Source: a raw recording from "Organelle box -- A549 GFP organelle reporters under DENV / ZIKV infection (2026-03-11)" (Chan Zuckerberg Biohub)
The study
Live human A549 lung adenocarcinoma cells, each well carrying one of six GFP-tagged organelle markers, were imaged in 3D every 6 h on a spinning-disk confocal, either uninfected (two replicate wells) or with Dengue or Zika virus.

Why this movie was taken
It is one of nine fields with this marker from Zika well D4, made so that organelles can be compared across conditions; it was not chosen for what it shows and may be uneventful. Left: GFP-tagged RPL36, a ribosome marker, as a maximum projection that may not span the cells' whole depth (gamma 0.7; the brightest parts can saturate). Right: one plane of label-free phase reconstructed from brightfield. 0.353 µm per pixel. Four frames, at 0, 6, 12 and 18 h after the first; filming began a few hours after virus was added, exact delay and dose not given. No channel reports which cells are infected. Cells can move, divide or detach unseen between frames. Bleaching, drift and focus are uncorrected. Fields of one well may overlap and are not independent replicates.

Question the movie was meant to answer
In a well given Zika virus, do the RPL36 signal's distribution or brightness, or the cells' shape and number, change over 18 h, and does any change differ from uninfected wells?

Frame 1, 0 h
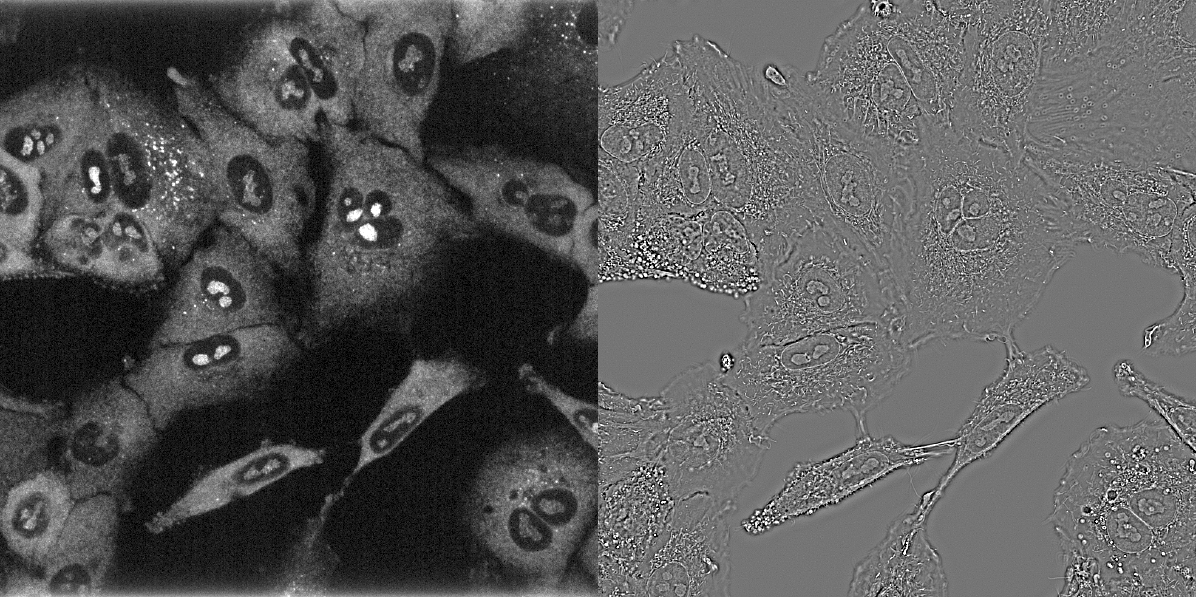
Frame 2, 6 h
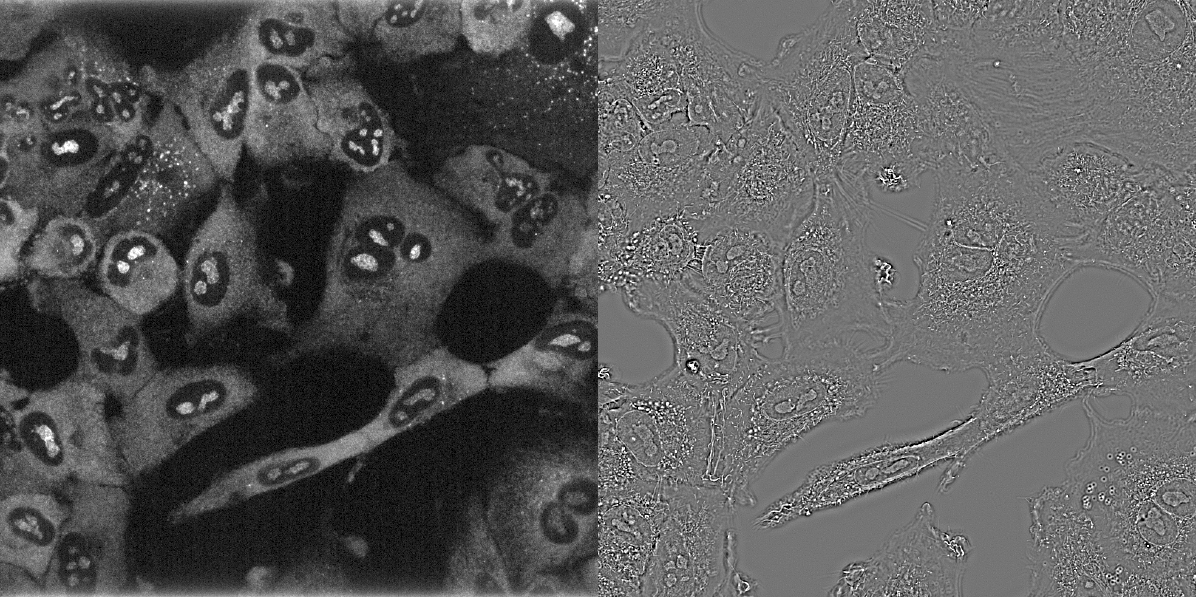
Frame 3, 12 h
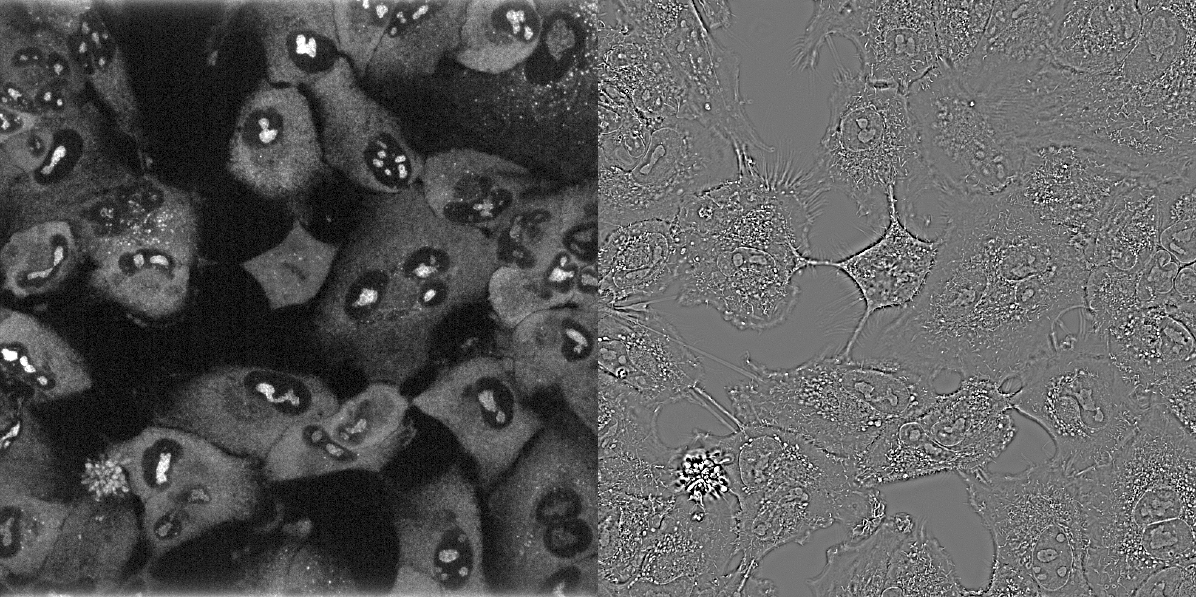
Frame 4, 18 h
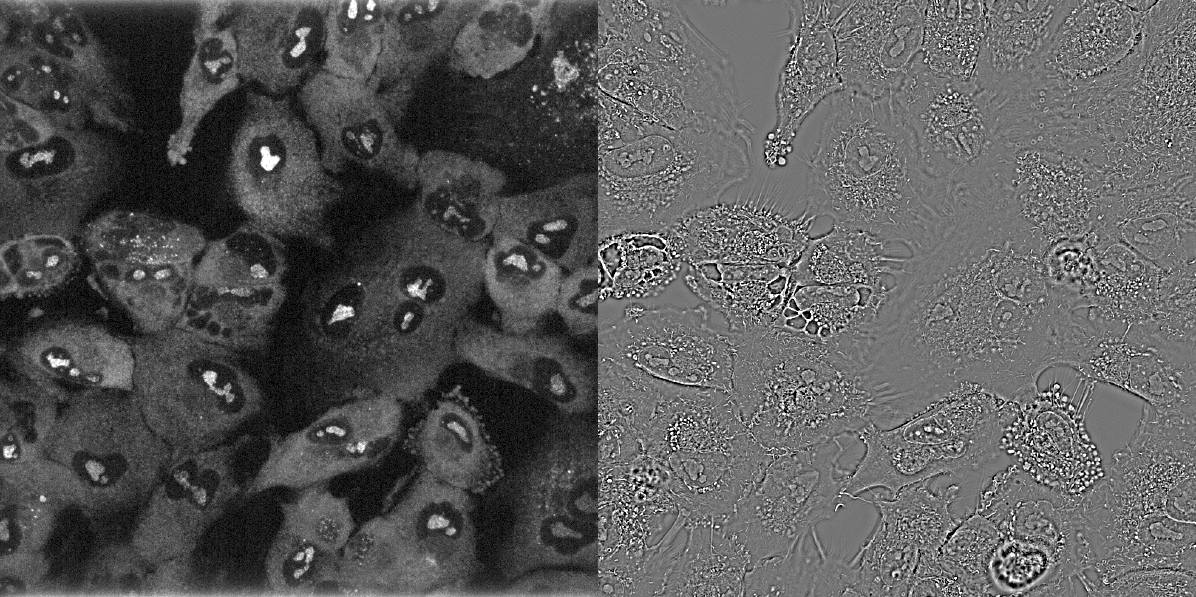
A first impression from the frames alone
A granular mass bends the nucleus hours before clear vacuoles open in what are probably the same cells. Seen: at 6 and 12 h the nuclei curve or flatten against a granular mass, with no large clear compartments. At 18 h smooth RPL36-poor vacuoles flank these nuclei, while nucleoli stay bright. Known: Zika reorganises ER beside the nucleus and can swell ER into vacuoles. Inference: a mechanical or organisational stage may precede ER swelling and could predict which cells will vacuolate. Cell identity across the 6 h gaps is probable, not certain.

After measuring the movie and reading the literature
Bent nuclei seen before vacuoles, link unproven
In a Zika-treated well, two cells whose nuclei curved around a grainy lump had clear bubbles at their positions six hours later, but three similar cells in other fields of the well did not, so the lump may be a known effect of Zika but is not shown to forecast bubbles.

The needed tests are missing: there is no viral, ER or nuclear-envelope marker, no dense tracking, and no blinded prediction test in infected and uninfected wells. The claim is narrowed accordingly.

Seen. In the left patch of this Zika-well movie a compact cell has its nucleus cupped round a grainy mass at 6 and 12 h, and a left-edge cell shows the same at 12 h. At 18 h cells at those two positions have bright-walled clear compartments, and nucleoli stay bright. RPL36 signal is 35-89 in vacuoles, 160 in cytoplasm and 230-254 in masses, but 31 and 92 in nuclei, so RPL36 alone cannot tell a vacuole from a nuclear lobe. Two of three vacuolated cells in the patch thus have a probable bent precursor. The third and richest probably came from a cell in metaphase at 12 h. A cupped nucleus and RPL36-poor patches are already there at 0 h.

Other movies. By unblinded eye, vacuolated cells appear in three of three other Zika fields, all one well, and in neither of two uninfected fields, where small RPL36-poor bodies do occur. About three ZIKV_1 cells with a mass at 12 h probably vacuolated by 18 h; not all had clearly bent nuclei. Three cells with bent nuclei, one in ZIKV_2 and two in ZIKV_3, did not vacuolate. The 5 of 8 total was chosen by outcome and is not a rate. Shuffled tiles gave 4 of 72 definite in Zika and 0 of 33 in controls (p = 0.215 by hand), or 12 of 72 and 4 of 33 with possibles. Solidity and texture showed no difference, and the vacuole detector failed.

Could imaging make it? A maximum projection can fake or deepen a GFP notch. The phase plane supports a curved outline at 12 h but is one plane.

Meaning. The likeliest reading (about 60%, inferred) joins two known Zika effects: one-sided clustering of replication vesicles, in about 80% of infected A549 cells by 24 h (PMC13288479), and ER-derived vacuoles (PMC6971992 citing Monel 2017). Pushing on the nucleus and forecasting of vacuoles are untested. Normal bean-shaped nuclei round the Golgi and centrosome remain the main rival. What is left as new is a candidate order at two positions; the record has no paper. Tracking at 10-15 min with ER, envelope and viral markers, blinded and with uninfected wells, would decide.

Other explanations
1. Ordinary bean-shaped A549 nuclei round the Golgi/centrosome, unrelated to infection (about 22%). For: curved nuclei and a granular patch also occur in uninfected wells (for example uninfected1, 12 h, near (235,375)). Shuffled scoring: definite bent/cupped 4 of 72 Zika tiles (3 cells or so, since two ZIKV_3 tiles are probably one cell at 12 and 18 h) versus 0 of 33 control tiles; hand-calculated one-sided Fisher p = 0.215. 'Possible' checks of 72 versus 4 of 33; together 12 of 72 (17%) versus 4 of 33 (12%). No demonstrated difference. One reader, who had already seen the movies; one 'definite' tile was already vacuolated; the sampler favoured bright nucleoli.
2. Post-mitotic reshaping or crowding (about 10%). For: likely mitosis at 12 h beside the patch, compact cells. Against: the central and left-edge cells keep one nucleus each from 6 to 12 h as matched.
3. Other causes, including a projection-made notch or different cells at 18 h (about 8%). Wrong matching taken alone is about 15-25% for the left-edge cell and less for the central cell.
Compatible with any: vacuoles from macropinosomes, lysosomes or fluid trapped between cells rather than ER; no membrane marker tests this.

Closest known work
Nearest opened: PMC13288479 (passages), fixed A549 cells; Zika and West Nile replication vesicles gather on one side of the nucleus at the centrosome within a vimentin cage, about 80% of ZIKV-infected cells by 24 h. Same cell line and similar one-sided mass. Different: stained and fixed; no vacuole follow-up in the passages read. What is left as new is only a candidate same-cell order, bent nucleus then vacuoles, at 2 positions in this movie.
PMC6971992 (passages): review citing Monel 2017, time-lapse and EM of ER-derived vacuoles and paraptosis-like death in Zika infection. Same kind of vacuole; no bent-nucleus stage in the passages. Monel 2017 itself not opened.
PMC10754076 (passages): live ER clusters converge into one perinuclear compartment of 50-300 µm2; no vacuole follow-up in passages read.
PMC13517270 (passages): toroidal or spherical Zika compartment beside the nucleus.
PMC8699624 (opened, a check: no match for nuclear deformation or vacuole words; its abstract, a check, describes a toroidal viroplasm).
PMC5915449 and PMC7381349 (passages): factory and organelle changes; no nuclear bend in the passages.
PMC10766649 (abstract only): SUN2 links nucleus and cytoskeleton in flavivirus replication.

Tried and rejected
Automatic nuclear segmentation and solidity in five movies and seeded solidity: failed the visible positives. Phase vacuole detector in six movies: marked one edge object in the main movie, debris elsewhere, and missed obvious vacuoles, so its zeros mean nothing. Phase texture: masses not different from control cytoplasm. Shuffled tiles: 4/72 versus 0/33 definite, 12/72 versus 4/33 with possibles; inconclusive. Not run: blinded prediction test, tracking of bent control nuclei, Dengue fields. Vacuole presence rests on unblinded viewing.

